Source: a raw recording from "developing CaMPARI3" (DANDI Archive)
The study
CaMPARI is a fluorescent calcium sensor that violet light converts permanently from green to red while calcium is high. It also dims reversibly on binding calcium, the opposite sign to GCaMP. The authors compared CaMPARI1 and candidate variants in living mouse visual cortex.

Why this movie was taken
It is one of many recordings made to compare variants. Mouse phpV16-1 (60 days old) expressed variant 16 from a PHP.N-capsid virus given retro-orbitally. Two-photon imaging at 950 nm, 70 µm deep by the recording's name, during visual stimulation of unstored type and timing. Left: fluorescence. Right: same area, fall below each pixel's 85th percentile in the clip, in noise units (1 black, 10 white), so a calcium rise would look bright. The clip runs 0 to 59.6 s, 150 frames 0.4 s apart, each averaging 12 raw frames; scale not recorded. It is a 172x172 px crop of a 512x512 field, enlarged 2-fold and smoothed in time and space; crop and excerpt were chosen from the authors' traces to include the clearest local dip, not at random. Motion and bleaching are uncorrected; noise mottle, tissue movement, stray light or vessel shadows can also show on the right. No label identifies individual structures.

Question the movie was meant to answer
Does this variant's fluorescence change during visual stimulation, and if so where and when?

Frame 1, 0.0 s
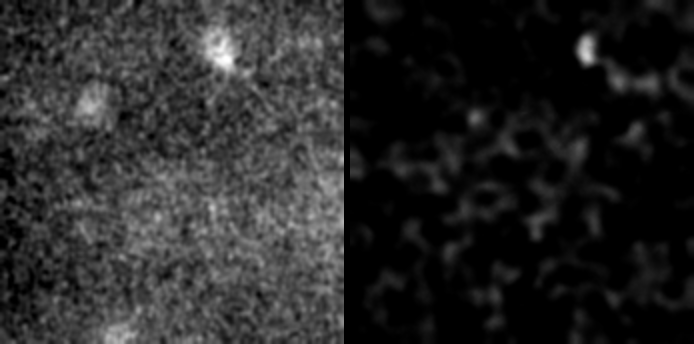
This is the superficial visual cortex of a living mouse, whose cells make CaMPARI variant 16 after a blood-borne virus delivered the gene. At 70 µm, mouse cortex is generally layer 1 or its border with layer 2: a dense felt of dendrites and axons with few cell bodies. The three compact bright bodies, one cut by the edge, are probably somata, and the dim haze is probably sensor in neuropil too fine to resolve here.

When neurons fire, calcium enters through voltage-gated channels and is then pumped out or buffered. Calcium binding to the sensor's calmodulin dims its green form rapidly and reversibly [PMC6542986], so a visually driven cell should darken and recover as calcium clears. Permanent conversion needs violet light, so this recording tests only the reversible dimming.

The upper soma is bright, while the strongest deficit forms a crescent that straddles the margin of one flank, with a weaker trail beyond. A calcium rise through a soma would be expected to dim most of its body. A one-sided edge fits tissue displaced from its usual position at least as well, and a small deficit lies off the same side of the left soma. One frame cannot separate these explanations, and stimulus timing is unknown, so this is not a confirmed resting baseline. The remaining weak deficits gather over the central neuropil; noise or a slightly different depth could give them, and calcium in many fine neurites is not excluded.

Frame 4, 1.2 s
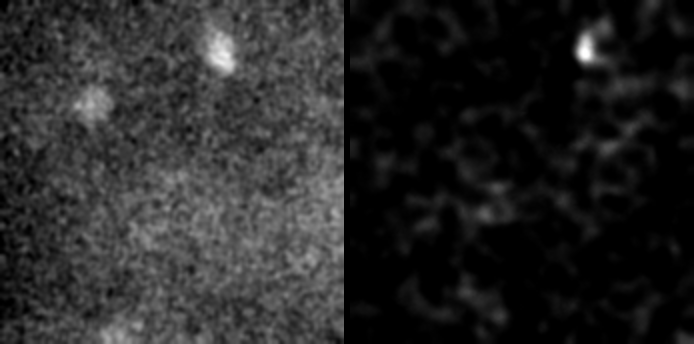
The tissue is probably still shifting through the focal plane, and no soma shows an even, body-wide calcium rise. The deficit on the upper soma's flank deepens steadily, and by 0.8 s the nearest part of the bright lower body has also dimmed by about a tenth, while the opposite half stays bright. By 1.2 s the deficit has a weak arm that points away from the cell. Somatic calcium entry would be expected to spread through a cell body this small within the interval and dim most of it, so a growing one-sided rim still fits displacement better, though a local change is not excluded.

A thin process, probably a neurite, leaves the soma's lower side at the start and is lost by 1.2 s. Its course does not become a clear deficit, as strong dimming of a normally visible process would. It more likely passed briefly through the plane of focus. The trail of deficit beyond the flank lasts to 0.8 s and is nearly lost by 1.2 s, and the small deficit beside the left soma nearly vanishes while that soma remains bright. The neuropil shows only weak, shifting deficits, with no coordinated response.

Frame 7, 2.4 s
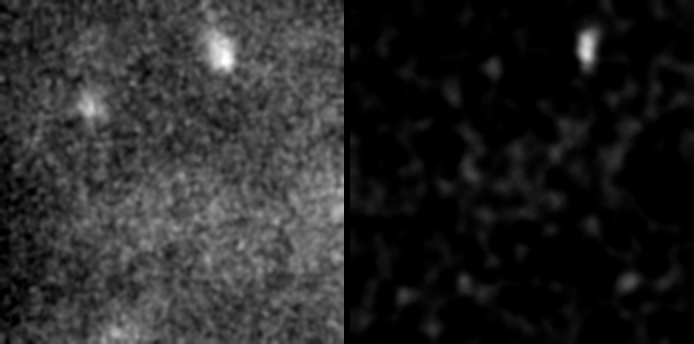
The upper soma still shows no body-wide calcium rise. It stays bright, and its lower body brightens again as the deficit on its flank eases slightly and, after 1.6 s, loses its branching end to become a bar about as long as the soma. A deficit that lies along the soma's margin and matches its length fits tissue that usually sits a little further to that side, though a neighbouring process dimming with calcium cannot be excluded.

From 2.0 s a faint extension shows more clearly at the soma's upper pole, probably a neurite, and the left soma looks narrower with a brighter core. Without a clear deficit over the left soma, this is more likely a small focal shift or noise than calcium-driven dimming. The neuropil shows only weak, scattered changes, with no coordinated visual response.

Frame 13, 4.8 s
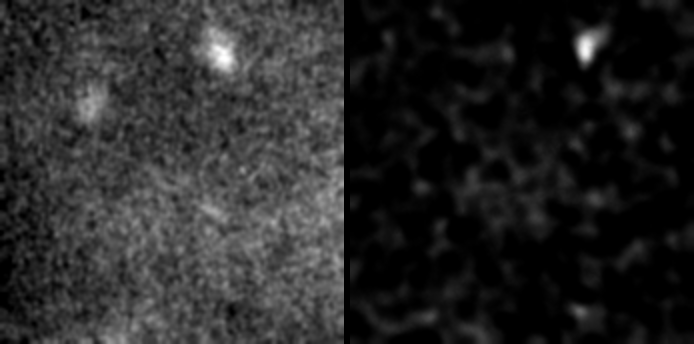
The tissue is probably moving through the focal plane again, with no clear calcium rise. The left soma is at its brightest near 3.2 to 3.6 s, then loses its core and becomes dimmer and more diffuse by 4.8 s. The soma at the lower edge fades into the neuropil from about 4.0 s, and a short process, probably a neurite segment, appears in the neuropil by 4.4 s and persists. Structures fading and appearing together fit a change in depth. Calcium entry could dim a soma, but neither fading soma develops a strong deficit over its body.

The upper soma stays bright. The deficit on its flank keeps its core but grows an arm away from the soma from 3.6 s, clearest at 4.0 to 4.4 s, then shortening. A faint thread also runs from its lower end at 3.6 to 4.0 s and then vanishes. Such branches could be neurites usually in this plane but now out of focus; calcium-driven dimming in a neighbouring dendrite remains possible. The neuropil is at its clearest near 2.8 s, and weak deficits then spread across it by 4.4 s. Calcium entering many fine neurites could do this, but so could the same change in depth.

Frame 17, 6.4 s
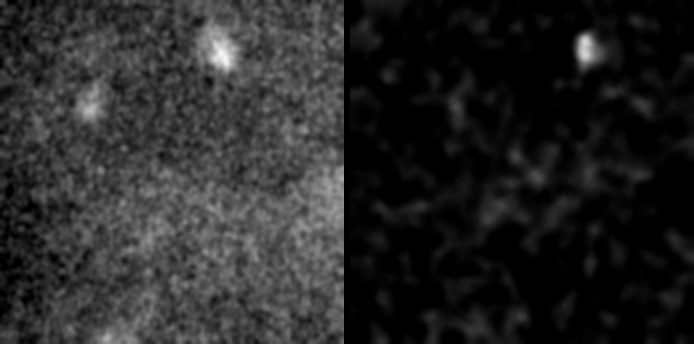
The tissue is probably drifting back toward its earlier depth, still without an even calcium rise through any soma. The left soma regains a compact core from 5.6 s, the soma at the lower edge partly returns, and the neurite segment in the neuropil weakens at 5.6 s and is lost by 6.0 s. The fading segment leaves no clear deficit along its course, as expected for a process leaving focus.

The upper soma stays bright. The deficit on its flank loses its arm by 5.6 s, then weakens slightly and gains a faint shoulder away from the soma at 6.4 s. A weak deficit also runs along the same flank of the left soma, clearest at 6.0 to 6.4 s, and this keeps that cell about 15% below its level near 3.2 s even though its core is compact. A one-sided deficit on the matching flank of two separate cells favours displacement of the tissue over calcium entry into separate neighbours, although equal patches of neuropil fluctuate almost as much. The neuropil shows weak deficits without a clear local response.

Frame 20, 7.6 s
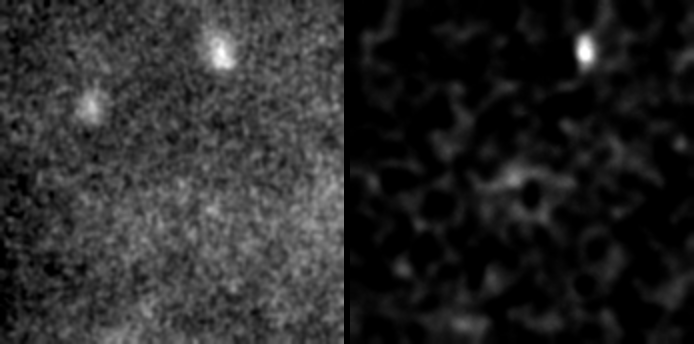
The neuropil is dimming more broadly, while no soma shows an even calcium rise. Weak deficits spread across the field by 7.6 s, and the central neuropil falls to its lowest level so far at 7.2 to 7.6 s, with an arc as its most distinct part. Calcium entering many fine neurites could dim this felt. A small depth change or the shadow of a dilating vessel could do the same, and without stimulus timing they cannot be told apart.

At the upper soma, the deficit on the flank intensifies by 7.2 s, then holds while its shoulder disappears. It overlaps the margin and the near side of the bright lower body, which is about a tenth dimmer than near 3.6 s, while the far side stays bright. An uneven loss like this fits displacement better than calcium spreading through the soma. The process below this soma faintly reappears at 6.8 s and is lost by 7.6 s, as expected if focus moves across it. The deficit's persistence since the start also argues against a single brief response.

The lower soma fades by 7.6 s as a weak deficit develops just inside from it, also compatible with displacement, while the left soma remains compact.

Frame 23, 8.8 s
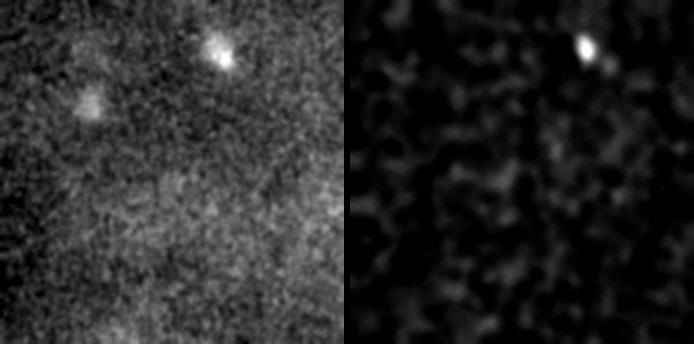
The neuropil dimming reaches its widest extent, and no soma shows a clear calcium rise. The central arc shrinks to a short curved segment by 8.0 to 8.4 s and nearly merges with its surroundings by 8.8 s, but weak deficits now cover most of the field and its mean brightness is the lowest so far. Over the same second all the somata hold or gain: the upper one brightens by several percent, the left one recovers and the lower one faintly returns. Shared network activity would more likely dim cell bodies along with their neurites. A small change in depth that leaves somata in focus, or shading by blood near the surface, therefore fits at least as well; visual stimulation alone can darken even a calcium-blind marker in mouse visual cortex [PMC12119086].

The deficit on the upper soma's flank becomes slightly smaller and tilts. A separate weak spot appears just beyond it at 8.0 s, peaks near 8.4 s and then eases. It is probably a neurite leaving focus, since arms and trails have come and gone on this side before, although local calcium-driven dimming cannot be excluded.

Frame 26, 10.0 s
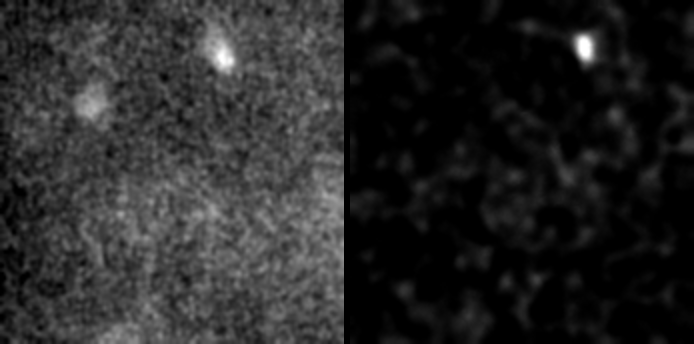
The neuropil is returning toward its brighter level, while the upper soma loses brightness. The widespread weak deficits thin out by 9.6 to 10.0 s. Calcium clearing from many fine neurites could brighten this felt, but so could a small change in depth. Faint threads, probably neurites, also become easier to follow in the lower neuropil from 9.6 s, which favours refocusing. A short diagonal segment in the central neuropil persists only weakly, near the level of the mottle.

The upper soma elongates and by 10.0 s is about 15% dimmer than at 8.8 s, with its brightness concentrated at the lower end and a dimmer extension at its upper pole. The strong deficit on its flank reaches its greatest strength at 10.0 s, still one-sided. Calcium entering the cell could lower its signal, but the loss is uneven and comes as the neuropil brightens, so a change in the part of the cell in focus is likelier. The left soma becomes slightly broader and does not dim. The separate spot beyond the flank fades by 9.2 s and is lost by 9.6 s, probably a neurite crossing focus, though a local calcium transient is possible. A faint trail extends from the main deficit past the soma's upper pole only at 10.0 s, too briefly to interpret.

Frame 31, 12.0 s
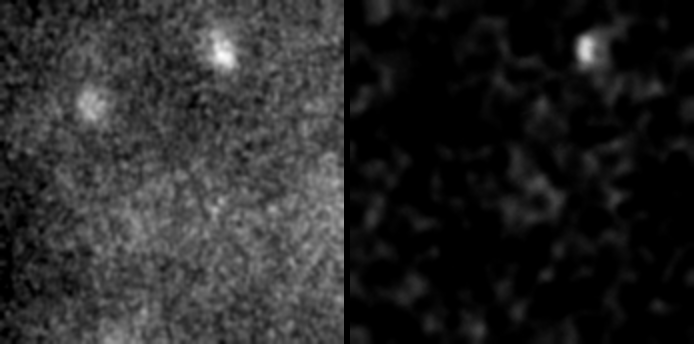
The tissue around the upper soma is probably moving part of the way back toward its usual position, and no cell body shows a clear calcium rise. The deficit on this soma's flank holds until 10.4 s, then weakens clearly by 11.2 s, and by 11.6 to 12.0 s gains a dim shoulder away from the soma. The soma broadens and its brightness is less concentrated at its lower end, but its total signal stays near the lower level reached at 10.0 s. A linked change in the soma's outline and its neighbouring deficit favours displacement or refocusing, although calcium clearing from an adjacent process could also lessen the deficit.

The trail past the soma's upper pole lasts to 10.4 s and is lost by 10.8 s. The central neuropil goes on brightening slightly, while beyond the flank a weak band lengthens by 11.2 s and then breaks up, and a faint central patch keeps changing shape. Both stay near the mottle, so they are not convincing calcium signals. The left soma becomes slightly more compact, without dimming.

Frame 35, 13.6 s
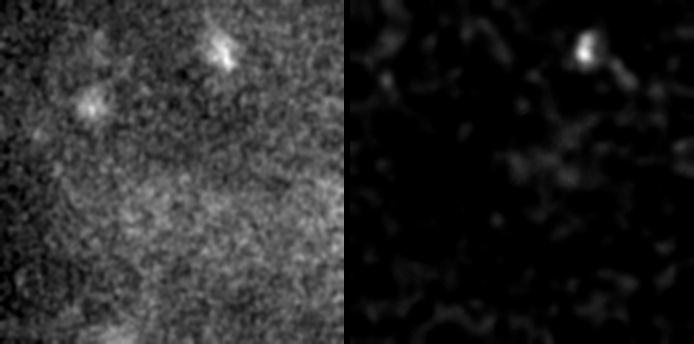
The upper soma dims again while the central neuropil brightens, so the tissue is probably moving through focus. After a partial recovery at 12.4 s, the soma loses about 15% of its signal by 13.6 s, including its bright lower end, and a dim extension, probably a neurite, shows again at its upper pole. The deficit loses its shoulder and strengthens at its own lower end over the same period, reaching further over the near side of the cell. Calcium entry could dim a soma by this much. However, the deficit remains strongest at one margin, and the left soma is at its brightest near 12.8 s, so a changed depth or position is likelier.

Beyond this flank, a weak patch at 12.8 s sharpens into a short, detached rod by 13.6 s. Its shape suits a neurite segment, either leaving focus or dimming as calcium enters; no process is resolved there in the fluorescence to decide. A small bright spot beside the left soma at 12.8 to 13.2 s, faint by 13.6 s, is probably another neurite crossing focus. The central neuropil patch breaks up as that region brightens, without a coordinated response.

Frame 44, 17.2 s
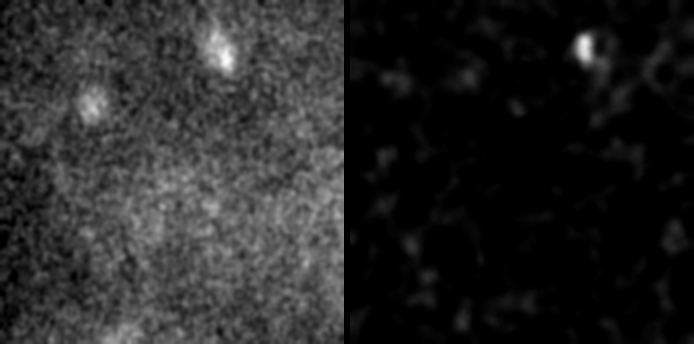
Both fully visible somata dip and start to recover at different moments while the central neuropil stays bright, so the tissue is probably swinging through focus. The left soma loses its core by 14.4 s, is about a fifth dimmer and irregular near 15.2 s, and becomes compact again by 16.8 to 17.2 s. Weak deficits cover part of its body at 15.2 to 15.6 s, with a stronger spot just off its upper margin. A calcium transient could dim and restore a soma over this time, but neuropil patches of the same size fluctuate nearly as much, so this is not a convincing response.

The upper soma becomes rounder and is at its dimmest near 14.0 s; its lower end recovers a little, then is dimmest at 16.0 s, about a quarter below its level at 8.8 s. The deficit on its flank weakens, then strengthens again by 16.8 s, still strongest at the margin. Calcium could contribute, but this lopsided, reshaping loss favours movement. The detached rod is lost by 14.4 s, while a faint arc lies outside the main deficit at 17.2 s.

In the central neuropil, a bright point appears by 14.4 s, peaks near 15.2 s and then fades, probably a neurite or bouton crossing focus. The weak patch nearby thins out by 16.8 s, without a coordinated response.

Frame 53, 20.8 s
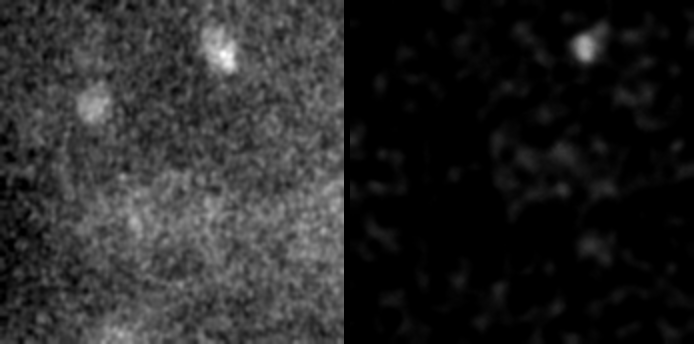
The tissue around the upper soma is probably still swinging through focus, and no cell body shows a sustained calcium rise. The soma's bright lower end recovers by 18.0 s and has dimmed again by about a tenth at 20.0 s. Meanwhile the deficit on its flank thins by 18.4 s into a weaker hook that curves away from the cell and trails beyond its lower end. It is a compact bar again by 19.2 s, then by 20.8 s becomes rounder and weaker with a short spur. Soma and deficit change together: as the deficit weakens the soma brightens. Such reshaping fits tissue moving across the plane better than a calcium transient in one fixed process, which should dim and recover along the same outline.

The left soma is irregular at 18.4 s, faintly ring-like at 20.0 s and broader by 20.8 s, without a deficit over its body. The ring could mark a dimmer nucleus, if this construct is kept out of the nucleus as many calcium sensors are, but noise could mimic it.

In the central neuropil, weak patches begin near 20.0 s and spread by 20.8 s. Calcium entry into fine neurites, altered depth or noise could each explain them.

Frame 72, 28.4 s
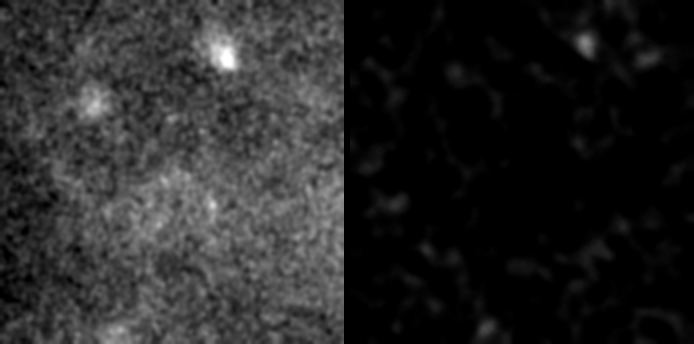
The upper soma regains brightness as the deficit beside it weakens, and part of that missing signal looks like a neurite moving in and out of focus. The soma's lower end brightens from 21.6 s and is compact and bright by 25.2 s. At 24.0 to 24.8 s its upper pole is forked, with a thin branch on the flank side, just as the deficit is weak. The branch then fades while the deficit returns with a curved arm at 26.0 s and becomes compact by 27.2 s, before weakening again by 28.4 s. Calcium clearing from the cell or a dendrite could do some of this, but the changing outline favours movement.

The left soma dims near 23.2 to 24.0 s, with weak deficits over part of its body, and recovers by 25.2 s. The size is close to that of fluctuations in equal patches of neuropil, so it is not a convincing calcium transient. The central neuropil patches are lost by 22.0 s, a weak band at 23.2 to 23.6 s also vanishes, and by 28.0 s this region is the brightest it has been. A bright point emerging there by 27.2 s is probably a bouton or neurite entering focus. The weak spot beside the lower soma at 28.4 s is too brief to interpret.

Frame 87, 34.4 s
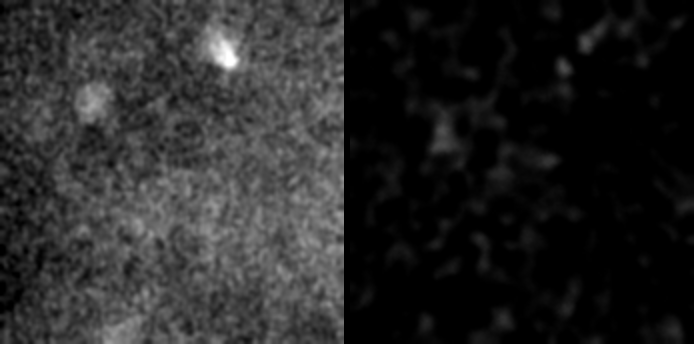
Neuropil and cell bodies change in opposite directions, which suggests the tissue is swinging through focus again. From about 30 s a broad stretch of neuropil beside and below the upper soma brightens, and it stays bright until about 34 s. At 31.2 to 31.6 s the upper soma dims by about 15% and weak deficits cover the lower half of the left soma; the upper soma recovers within about a second. Calcium entry could dim both somata briefly, but the brightening neuropil and a deficit that stays concentrated at one flank favour a depth change; stimulus timing is unknown.

The deficit on the upper soma's flank spreads away from the cell at 30.4 s, gathers into a strong compact spot by 31.2 s, as the soma dims, then weakens to a thin bar with an arm by 34.4 s. A small deficit is clear by the soma's lower end on the opposite side from 34.0 s. A shift that uncovers one edge while covering the other would give this exchange, though calcium entering a separate neurite could add the second spot.

From 32.0 s a weak deficit lies at and under the left soma's lower margin and persists through 34.4 s, so a response in the adjoining neuropil is possible, but movement is at least as likely. The bright point in the central neuropil flickers until 33.6 s and is lost by 34.4 s, as expected for a bouton or neurite leaving focus.

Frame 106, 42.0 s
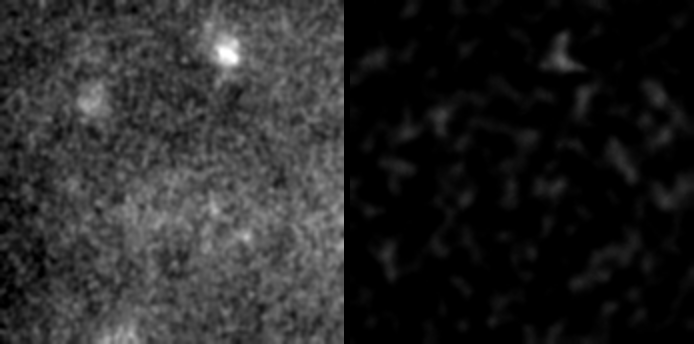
The upper soma's flank fills in with signal, while shared drift of the tissue now shows along the lower margins of the cells. The deficit that marked this flank since the start is nearly lost by 35.6 s and gone by about 38 s, as the flank itself brightens and the bright body broadens toward it. From 36.4 s a deficit lies along the soma's lower margin and opposite flank; it fades near 40.8 s and returns by 42.0 s as a spire with a broad foot. The soma dips by about a tenth near 36.8 s and is back by 38.8 s, too small and too close to this reshaping to call a calcium rise.

Since about 8 s the surrounding neuropil has drifted by roughly a tenth of a soma's width toward the upper soma's pole. That shift is enough to produce the lower-margin deficits on both fully visible cells, but only about a quarter of the old flank deficit. The flank probably also changed depth; slow calcium clearance from a neighbouring process, or from that part of the cell, is not excluded.

The left soma's lower-side deficit is most compact at 35.6 s, then weak and changing shape while its body stays visible. In the central neuropil, a curved thread at 36.8 s and two points at 42.0 s are probably neurites or boutons crossing focus. The scattered weak patches at 42.0 s show no coordinated response.

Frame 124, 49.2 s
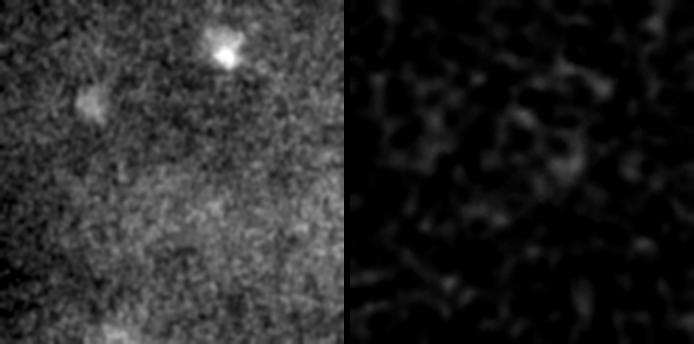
The tissue probably stays close to its new position, and no cell body shows a body-wide calcium rise. The spire beside the upper soma breaks up by 43.2 s, and smaller deficits then recur along the soma's lower margin, strongest near 46.0 s. The left soma also carries a weak deficit along its lower side from about 44.0 to 46.8 s. The same lower edge on two separate cells favours a shared shift over calcium entering separate neighbours. The upper soma stays bright at its lower end while a dimmer extension, probably a neurite or more of the cell body, comes and goes at its upper pole, as expected if focus still wavers.

The two bright points in the central neuropil are lost by 43.2 s. At 48.8 to 49.2 s the neuropil dims weakly across most of the field, with a patch between the upper soma and central neuropil and a band trailing from that soma's lower margin, while the upper soma itself does not dim. Calcium entry into many fine neurites could begin this way, but a depth change or a shadow from dilating vessels would do so too, and so broad an onset does not point to particular cells.

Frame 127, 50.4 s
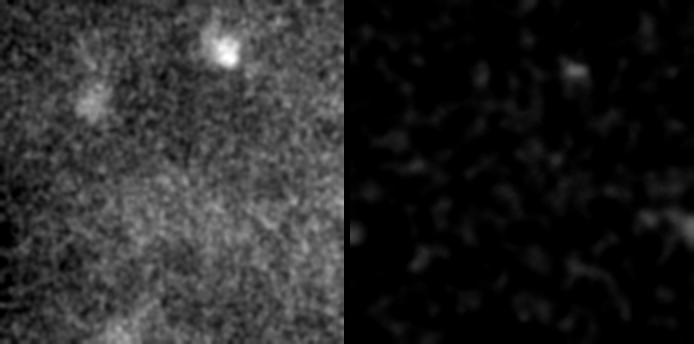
The widespread weak neuropil dimming continues through 49.6 s, then clears by 50.4 s, so it lasts under two seconds, and no cell body shows a body-wide calcium rise. The patch between the upper soma and central neuropil breaks up by 50.0 s and leaves only a faint spot by 50.4 s. Calcium clearing from fine neurites could look like this, but so could a brief depth change or a passing change in blood volume.

At the upper soma, the trailing band of deficit shortens and gathers by 50.4 s into a compact bar along the lower margin, while the bright core moves slightly away from that margin. The paired change again favours displacement over calcium entering a neighbouring process.

A faint thread near the left soma, clearest at 50.4 s, is probably a neurite entering focus, while that soma looks more diffuse without a deficit over its body. A new deficit at the neuropil's edge, on the upper soma's side of the field, strengthens from 50.0 to 50.4 s; local calcium entry, movement or a passing shadow could each explain it.

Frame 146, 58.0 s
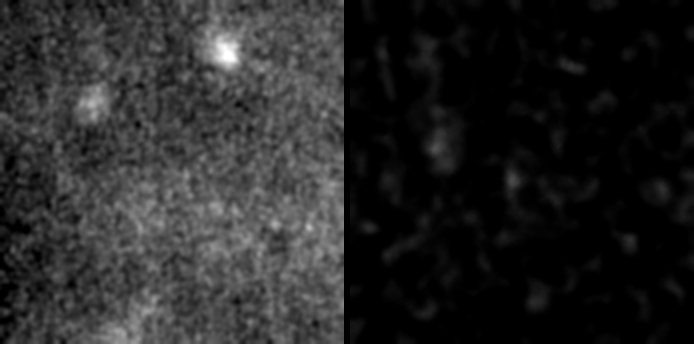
Central neuropil shows a weak, brief dimming, while no cell body shows an even, body-wide calcium rise. Scattered deficits appear there from 55.2 s, merge by 56.4 to 56.8 s into a patch broader than a soma, and are lost by 58.0 s; a fainter group in the neuropil on the upper soma's side of the field comes slightly earlier, near 54.8 to 56.0 s. Calcium entering many fine neurites and then clearing could do this, but a shift in depth, a passing shadow or noise could too, since the patch is only slightly above the mottle and stimulus timing is unknown.

A second deficit lies just beyond the left soma's lower side, small at 56.8 s and broader but diffuse by 58.0 s. The soma itself stays bright, so any calcium response would be in adjoining neuropil. This side has dimmed before, so movement remains likely.

The upper soma dips by about a tenth near 51.6 s and recovers by 53 s, within the range of its earlier focus swings, and its lower-margin deficit weakens to a thin bar by 57.6 to 58.0 s, probably as displacement lessens. The neuropil-edge deficit is much weaker at 51.6 s and lost by about 53 s, so it was not sustained.

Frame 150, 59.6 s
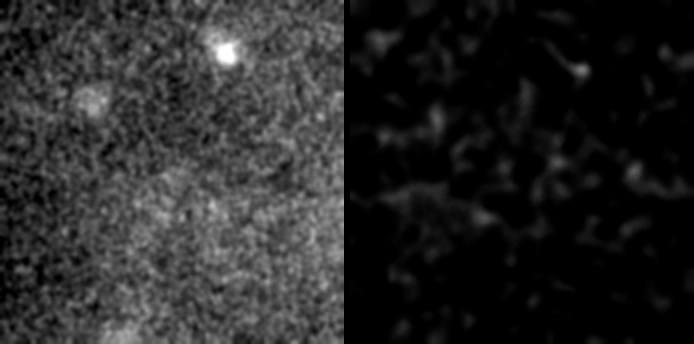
The recording ends without a body-wide calcium rise in any cell body. The upper soma's brightness tightens at its lower end while a dim extension shows at its upper pole. Over the same interval, its thin lower-margin deficit becomes a hook by 58.8 s, then a stronger spot with an arm along the flank opposite the original one. This paired change again favours displacement over calcium entering a neighbouring neurite. The broad deficit below the left soma breaks up, and a narrower one settles at its lower margin by 59.2 to 59.6 s, while most of its body stays visible.

Weak neuropil deficits spread by 59.6 s, including a band that begins near 58.8 s. Calcium entry into fine neurites is possible, but noise, perhaps less smoothed at the clip's end, or movement explains them as well.

Overall, this minute gives no convincing visual response. The neurons may still have fired: dimming too small for this variant to reveal, or masked by movement, would be missed.

